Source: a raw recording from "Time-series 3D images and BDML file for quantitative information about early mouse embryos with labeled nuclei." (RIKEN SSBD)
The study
Fifteen ICR mouse embryos with fluorescent histone H2B were imaged in 3D every 10 min for about 3.5 days from the pronuclear stage, to develop a method for segmenting nuclei. Eleven carry H2B-mRFP1; four, imaged under different conditions, carry H2B-mCherry.

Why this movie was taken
It is one recording of that collection, not chosen for any event. It shows one living preimplantation embryo (Jcl:MCH(ICR)) in culture, with no treatment or stimulus recorded. Grey is H2B-mRFP1, marking chromatin: nuclei, mitotic chromosomes and polar-body chromatin. Cell outlines are not labelled. It was imaged by confocal fluorescence with a 20x oil lens. There are 11 frames, 8 h 20 min apart, from 0 h to 83 h 20 min after imaging began (times inferred from file numbers; time since fertilisation unknown). Only every 50th time point is present, so whole divisions can fall between frames and single nuclei cannot be reliably followed. Each frame is a maximum projection of 51 planes 1.75 µm apart, so nuclei at different depths can overlap. Stacks were lightly smoothed and enlarged to 0.2 µm per pixel; field 102 x 103 µm. Contrast is fixed (gamma 0.55, brightest spots clipped), with no bleaching or drift correction.

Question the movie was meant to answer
How do the number, size, shape, brightness and arrangement of the labelled nuclei compare from one sampled time point to the next?

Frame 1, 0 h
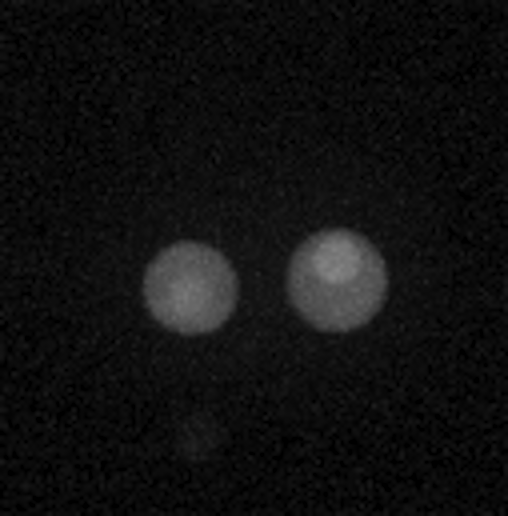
The system is a mouse embryo living on its own reserves at the start of development. After fertilisation, the egg and sperm genomes sit in separate pronuclei, replicate their DNA, and meet on the first mitotic spindle. Cleavage then divides the cytoplasm without growth, so in other mouse embryos nuclei multiply and shrink before compaction and the blastocyst. H2B-mRFP1 reports chromatin and any unincorporated nuclear histone, so this recording probes division number, nuclear size and arrangement, but not cell boundaries.

The embryo now holds two interphase nuclei, each smooth, round and about 19–21 µm across, with no condensed chromosomes. Given the stated pronuclear start, they are most likely the two pronuclei, swollen by nuclear import and decondensed chromatin. The slightly larger one could be paternal, as is usual in mouse, but nothing here marks parental origin. They remain some 10 µm apart in projection; without cell outlines, a two-cell embryo cannot be strictly excluded.

The larger nucleus contains a brighter disc about 9 µm wide. It is probably a nucleolus precursor body that has taken up labelled histone: in mouse zygotes these bodies fuse into a single large one per pronucleus (PMC6101414), and the larger pronucleus of three sibling embryos carries the same disc. A polar body at another depth is a poor explanation, because a maximum projection hides anything dimmer than the pronucleus. The faint patch away from both nuclei is probably polar-body chromatin, and it is far dimmer.

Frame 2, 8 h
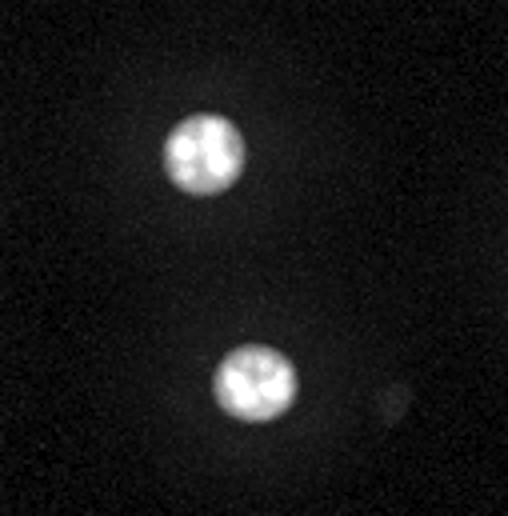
The embryo has most likely completed its first mitosis and now holds two interphase blastomere nuclei. Pronuclei normally draw together before dividing, whereas these nuclei lie about 47 µm apart centre to centre (about 30 µm before), matched in size and texture as sister nuclei would be. This strengthens the pronuclear reading of the first frame, although spindle and cleavage fell between samples. Each nucleus has shrunk to about 16–17 µm, as expected when a daughter nucleus imports material from half the cytoplasm.

H2B-mRFP1 is much brighter, more than the smaller volume alone would readily explain; labelled histone has probably kept being made and maturing, then loaded onto newly replicated DNA. Its rounded patches, a few µm wide, may be heterochromatin around nucleolus precursor bodies, or free histone held in those bodies; clipping hides their structure. They are not discrete mitotic chromosomes.

The faint patch, probably polar-body chromatin, now lies beside one nucleus, so the embryo may have turned.

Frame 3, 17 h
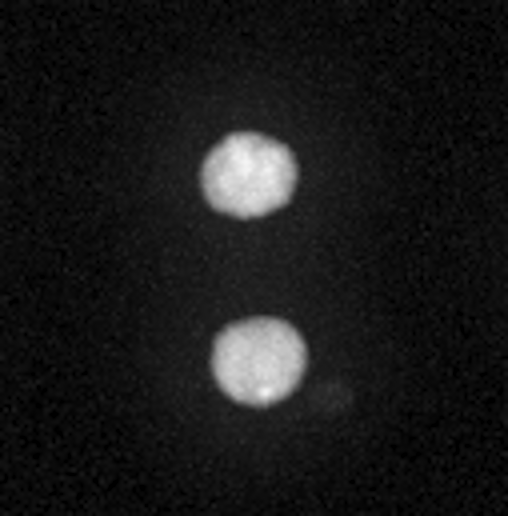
The embryo remains at the two-cell stage and is passing through a long interphase: it still has two round nuclei, with no condensed chromosomes. Each has widened from about 16–17 to 18–20 µm, roughly 1.5-fold in volume if near-spherical, probably through continued nuclear import and chromatin decondensation. The mouse second cell cycle typically lasts close to a day, with DNA replication early, a long G2 and the main wave of embryonic genome activation. This timing fits, but H2B does not report transcription or cycle phase.

H2B-mRFP1 has lost its large saturated patches and is dimmer and more even, apart from one small focus near the edge of one nucleus. Labelled histone has probably spread from nucleolus-associated pools or heterochromatin into chromatin across the nucleus. Swelling dilutes it too: outside the patches the signal fell by only about 15% while volume rose about 1.5-fold, so no loss of label, by bleaching or falling supply, is needed to explain the dimming there.

The nuclei are closer in projection (about 38 versus 47 µm), as is the probable polar-body chromatin to its neighbouring nucleus. Embryo rotation could explain both, so this need not be migration.

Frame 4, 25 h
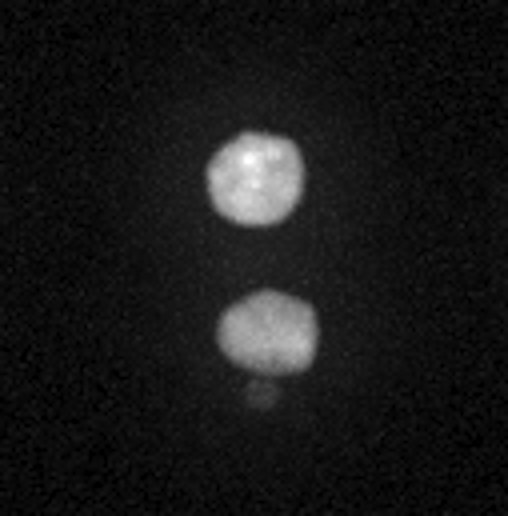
The embryo is still at the two-cell stage, its blastomeres having apparently gone at least 16 h 40 min without another division. Both nuclei remain in interphase, with no condensed chromosomes. That fits the long second cycle of mouse embryos, where G2 takes up much of the time, so they are probably in G2; a two-cell block could look the same at this point.

Nuclear growth has slowed: the nuclei span about 17–20 µm, little more than before. They now differ, however. One stays nearly round with a few bright H2B-mRFP1 foci, perhaps clustered heterochromatin, while its sister is dimmer, smoother and angular, about 20 by 17 µm with a flattened side. Cytoskeletal forces or a nearby cortex could deform it; greater depth could dim it, so this is weak evidence for asynchronous cycles.

The nuclei lie closer in projection, about 31 versus 38 µm, and the probable polar-body chromatin has shifted around its neighbour, again consistent with the embryo turning.

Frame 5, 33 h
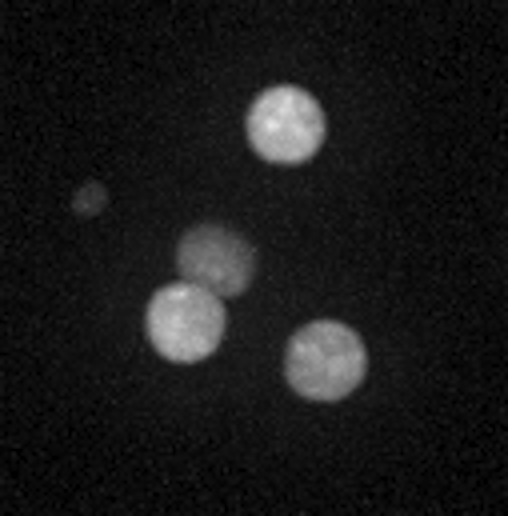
Both blastomeres have divided, and the embryo now has four interphase nuclei, most likely one per cell. This rules out the two-cell block considered earlier and supports a late, probably G2, state at 25 h. Both mitoses fell within one sampling gap, so any asynchrony was under about 8 h. All four nuclei are smooth and round with no condensed chromosomes, so they have already reassembled and expanded since mitosis.

Each nucleus spans about 16–17 µm, against 17–20 µm before. That is roughly two-thirds the volume, more than the half that halved cytoplasm alone would give. In other mouse embryos nuclei likewise scale with cell size within a stage, yet fill a growing share of the cell from one stage to the next, without a change in import rate at the stages tested (PMC4913252). Small H2B-mRFP1 foci persist, possibly heterochromatin.

Two nuclei partly overlap in projection, so the four-cell embryo probably has its cells at different depths, perhaps tetrahedrally. The dimmer, blurrier one is probably deeper rather than poorer in histone. The probable polar-body chromatin now lies well outside the group, about 28 µm from the nearest nucleus, consistent with cleavage and embryo turning rearranging the contents.

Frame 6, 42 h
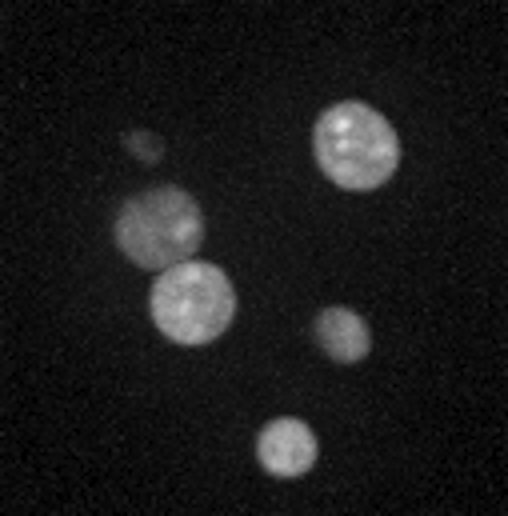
The embryo has begun its third cleavage asynchronously and now has five interphase nuclei: three large undivided ones and two small ones that are most likely sisters. The small pair flanks the former position of one four-cell nucleus, about 25 µm apart in projection, which favours separate daughter cells over a fragmented nucleus, although cell outlines are unlabelled. Mouse blastomeres commonly divide hours apart at this stage, so a transient five-cell embryo is expected.

The small nuclei span only about 10–12 µm, roughly a third of the volume of a four-cell nucleus at 33 h. The previous cleavage left settled daughter nuclei at about two-thirds of their parents' volume, so these are well short of that; they probably re-formed recently and are still importing and decondensing.

The other three have meanwhile swollen from about 16–17 to 17–18 µm and show clearer H2B-mRFP1 foci, probably pericentromeric heterochromatin, which gathers into typical chromocentres at the four-cell stage in other mouse embryos (PMC3517311). They may be in G2, close to dividing, but none has condensed chromosomes. The probable polar-body chromatin again lies nearer a blastomere nucleus, consistent with the embryo rearranging or turning.

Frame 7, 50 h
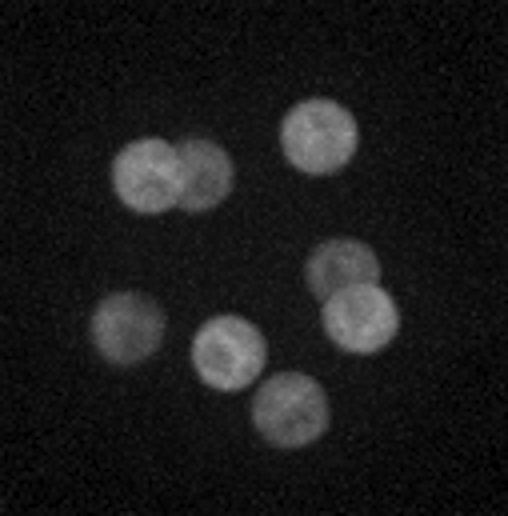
The embryo has completed its third cleavage and now holds eight interphase nuclei, most likely one in each of eight blastomeres. The three large nuclei seen at 42 h have evidently divided, giving six that join the earlier small pair. All eight are round, without condensed chromosomes, and about 15 µm across, so the early and late dividers can no longer be told apart by size.

That uniformity supports the view that the small pair had only just re-formed: to match the others, those nuclei must have grown from about 10–12 µm, at least doubling in volume on average. Compared with the undivided nuclei at 42 h, each is about two-thirds the volume, again more than halved cytoplasm alone would leave, so nuclei are probably taking a larger share of each cell, as measured in other mouse embryos (PMC4913252).

H2B-mRFP1 is more even, its bright foci largely gone, probably as chromatin decondensed after mitosis; weak darker areas may be nucleoli. The nuclei lie around a chromatin-free centre, but compaction cannot be judged without cell outlines. The probable polar-body chromatin is no longer visible, perhaps hidden by a nucleus, faded or degraded.

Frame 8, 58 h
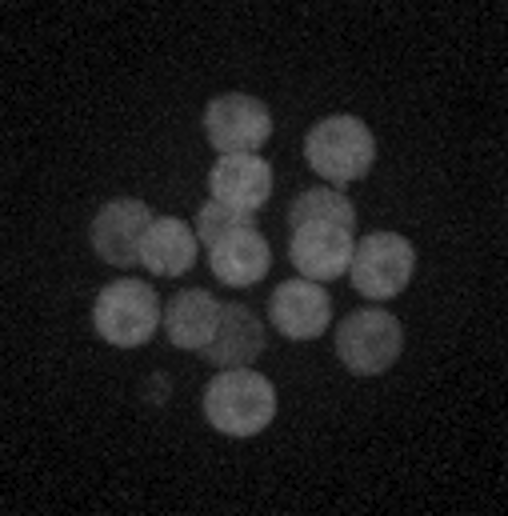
The embryo has completed its fourth cleavage and now holds about sixteen interphase nuclei, twice the eight at 50 h. All are rounded with no condensed chromosomes, so every blastomere has probably divided and re-formed its nuclei within the gap. The nuclei still span roughly 65–70 µm overall, so the same embryo has been partitioned further without evident growth.

Nuclear diameter has fallen from about 15 to 11.5–14.5 µm, near two-thirds the volume on average. Several smaller nuclei now occupy the formerly chromatin-free centre, while many of the largest lie at the periphery. In other mouse embryos, this round creates smaller inner cells and larger outer ones, the first step toward inner cell mass and trophectoderm. That may be happening here, but projection hides depth, and later division could also make some nuclei smaller.

H2B-mRFP1 is dimmer, probably because labelled histone is shared among more genomes, with bleaching possible. A faint peripheral patch suggests the polar-body chromatin was hidden at 50 h rather than fully degraded.

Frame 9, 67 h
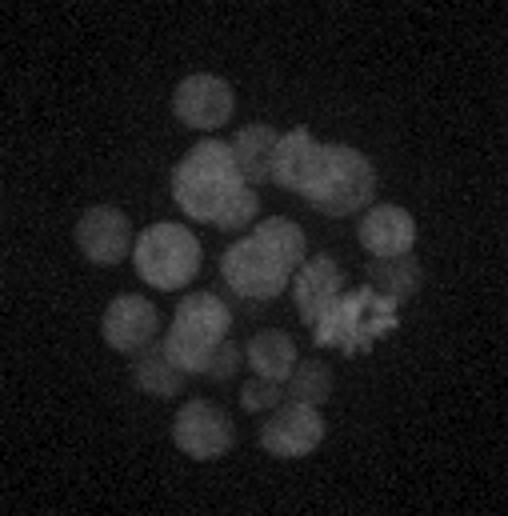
The embryo has entered its fifth cleavage asynchronously: it now holds roughly 22–25 chromatin bodies, up from about sixteen nuclei, so perhaps half its cells have divided. Overlap makes the count approximate.

At least one cell is caught in mitosis, the first seen here. Its chromatin is bright and ragged, with short projections around a dark centre, unlike the smooth interphase nuclei. This looks like a prometaphase or metaphase ring seen near the spindle axis, before sister chromatids part; H2B-mRFP1 is brighter there because condensation concentrates it. A second body across the embryo is less bright but also granular, with a ragged, protruding edge, so another cell is probably in an early stage of mitosis, though a neighbouring nucleus overlaps it.

Interphase nuclei now span about 9–14.5 µm. The largest probably belong to cells yet to divide, the smallest to recent daughters. This mixture makes size a poor guide to inner versus outer fate.

The nuclei occupy about 70 by 78 µm against 65–70 µm, but one outlying nucleus accounts for the extra length; the rest fit within about 70 by 68 µm. Nuclei still occupy the centre too, so the embryo has not clearly expanded and no blastocoel is evident. Polar-body chromatin cannot be confidently separated from small, dim nuclei.

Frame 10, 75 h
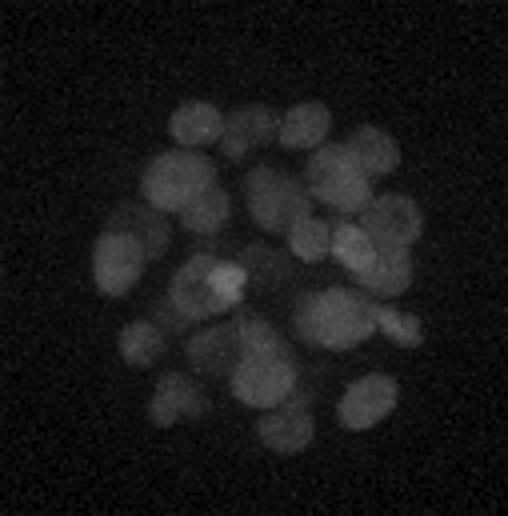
The embryo is still working through its fifth cleavage and now holds roughly 27–32 chromatin bodies, up from about 22–25, so it is nearing the 32-cell stage; overlap keeps the count approximate. The ragged figures of 67 h are gone, and mitosis normally lasts about an hour, so the clearly mitotic cell has probably divided, though its daughters cannot be identified.

One compact clump, about 7–8 µm wide, is far brighter than most interphase nuclei. It may be mitotic chromosomes, perhaps a metaphase plate seen obliquely, or pyknotic chromatin from a dying cell. A narrow body near the edge, about 10 by 5 µm, is equally ambiguous.

Interphase nuclei are dimmer, consistent with histone dilution, bleaching or both. Several peripheral nuclei are oval, about 12–13 by 9–10 µm, possibly because outer cells are flattening into trophectoderm. The nuclei occupy about 67 by 71 µm, essentially the same space as the main group at 67 h, so the embryo has kept subdividing without expanding; no blastocoel is evident.

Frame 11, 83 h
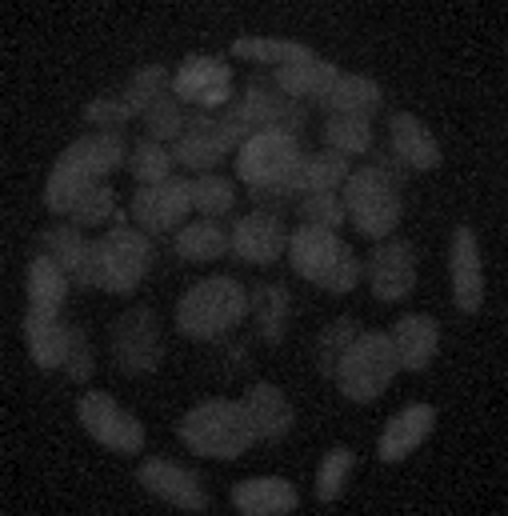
The embryo has very probably become an expanded blastocyst. Its nuclei now span about 93 by 96 µm or slightly more, since the lowest reach the field edge, against 67 by 71 µm at 75 h: roughly 2.5-fold in enclosed volume if near-spherical. Cleavage alone does not enlarge an embryo; in other mouse embryos, trophectoderm pumps sodium inward, water follows, and tight junctions retain the fluid.

Slender nuclei, up to about 17 by 6 µm, now lie along the rim, as expected of stretched trophectoderm seen edge-on, supporting the flattening suspected at 75 h. Smaller, rounder nuclei crowd one side, probably including the inner cell mass, while the sparse opposite side probably holds the blastocoel. Broad nuclei there may be trophectoderm seen face-on.

Roughly 40–48 nuclei are visible, so some cells have entered the sixth cleavage. H2B-mRFP1 is dimmer still, through dilution, bleaching or both. The bright clump is gone. One mottled nucleus with an uneven edge is about twice as bright as a typical neighbour; it could be condensing for mitosis or dying, whereas overlap alone would not brighten it in a maximum projection.

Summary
The embryo appears to develop as expected from pronuclear stage to blastocyst, subdividing inherited cytoplasm and then building an epithelium that encloses fluid. Two nuclei at 0 h, most likely pronuclei, gave way by 8 h to two smaller, well-separated blastomere nuclei. These persisted to 25 h, fitting the long second mouse cell cycle with its embryonic genome activation, which H2B does not report. Four nuclei were present at 33 h, five at 42 h (one blastomere had apparently divided ahead of the others), eight at 50 h and about sixteen at 58 h. The fifth cleavage was asynchronous: at 67 h one cell was clearly in mitosis, and a second probably so, among roughly 22–25 chromatin bodies, rising to 27–32 at 75 h. By 83 h the embryo held roughly 40–48 nuclei across at least 93 µm. Slender rim nuclei, probably trophectoderm, and a crowded side, probably including the inner cell mass, indicate an expanded blastocyst. Cavity and lineages are inferred from nuclei alone.

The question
The movie answers this partly. Nuclear number is clear from 0 to 50 h and approximate from 58 h, when nuclei overlap. Diameter fell from about 19–21 µm (0 h) to 16–17 (33 h), 15 (50 h) and 11.5–14.5 (58 h), regrowing between divisions (8 to 17 h; the small pair after 42 h). Nuclei stayed mostly round until 75 h, then many were elongated at 83 h; ragged mitotic chromatin appeared at 67 h. H2B-mRFP1 brightness peaked at 8 h and later dimmed. Nuclear swelling can explain most of the first fall, to 17 h; later dilution, bleaching and depth cannot be separated. Arrangement changed from separated nuclei to a cluster (58–75 h), then a hollow-looking sphere (83 h). Division timing and lineage remain unresolved.

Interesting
First, nuclei fell to about two-thirds of their previous volume per cleavage, not half, so total nuclear volume rose roughly from 9,000 to 18,000 µm³ between 33 and 58 h. The nuclear share of the embryo probably increases, as reported in other mouse embryos, where a developmental program acts alongside cell size and import rate does not change from the 2- to the 8-cell stage (PMC4913252). Confidence is moderate, since cell-cycle phase varies; segmenting the full 3D series at matched phases, with a membrane marker, would test it.

Second, one blastomere led the third cleavage at 42 h. Its descendants might favour inner positions, as proposed for early dividers (reviewed in PMC5563281). The lead is fairly certain, any fate bias speculative; tracking the 10-min data and staining CDX2 and NANOG in sibling experiments would test it.

Third, the nuclear array kept nearly the same size from 58 to 75 h, apart from one outlying nucleus at 67 h, then enclosed about 2.5-fold more volume by 83 h. This is probably rapid first cavitation; an earlier expansion and collapse between frames cannot be excluded. Two of three sibling embryos already looked hollow at 75 h, and the third did not by 83 h, so timing varies. Expansion is very likely, its history unknown; intermediate frames, a membrane dye and ouabain, which blocks the sodium pump, would help.

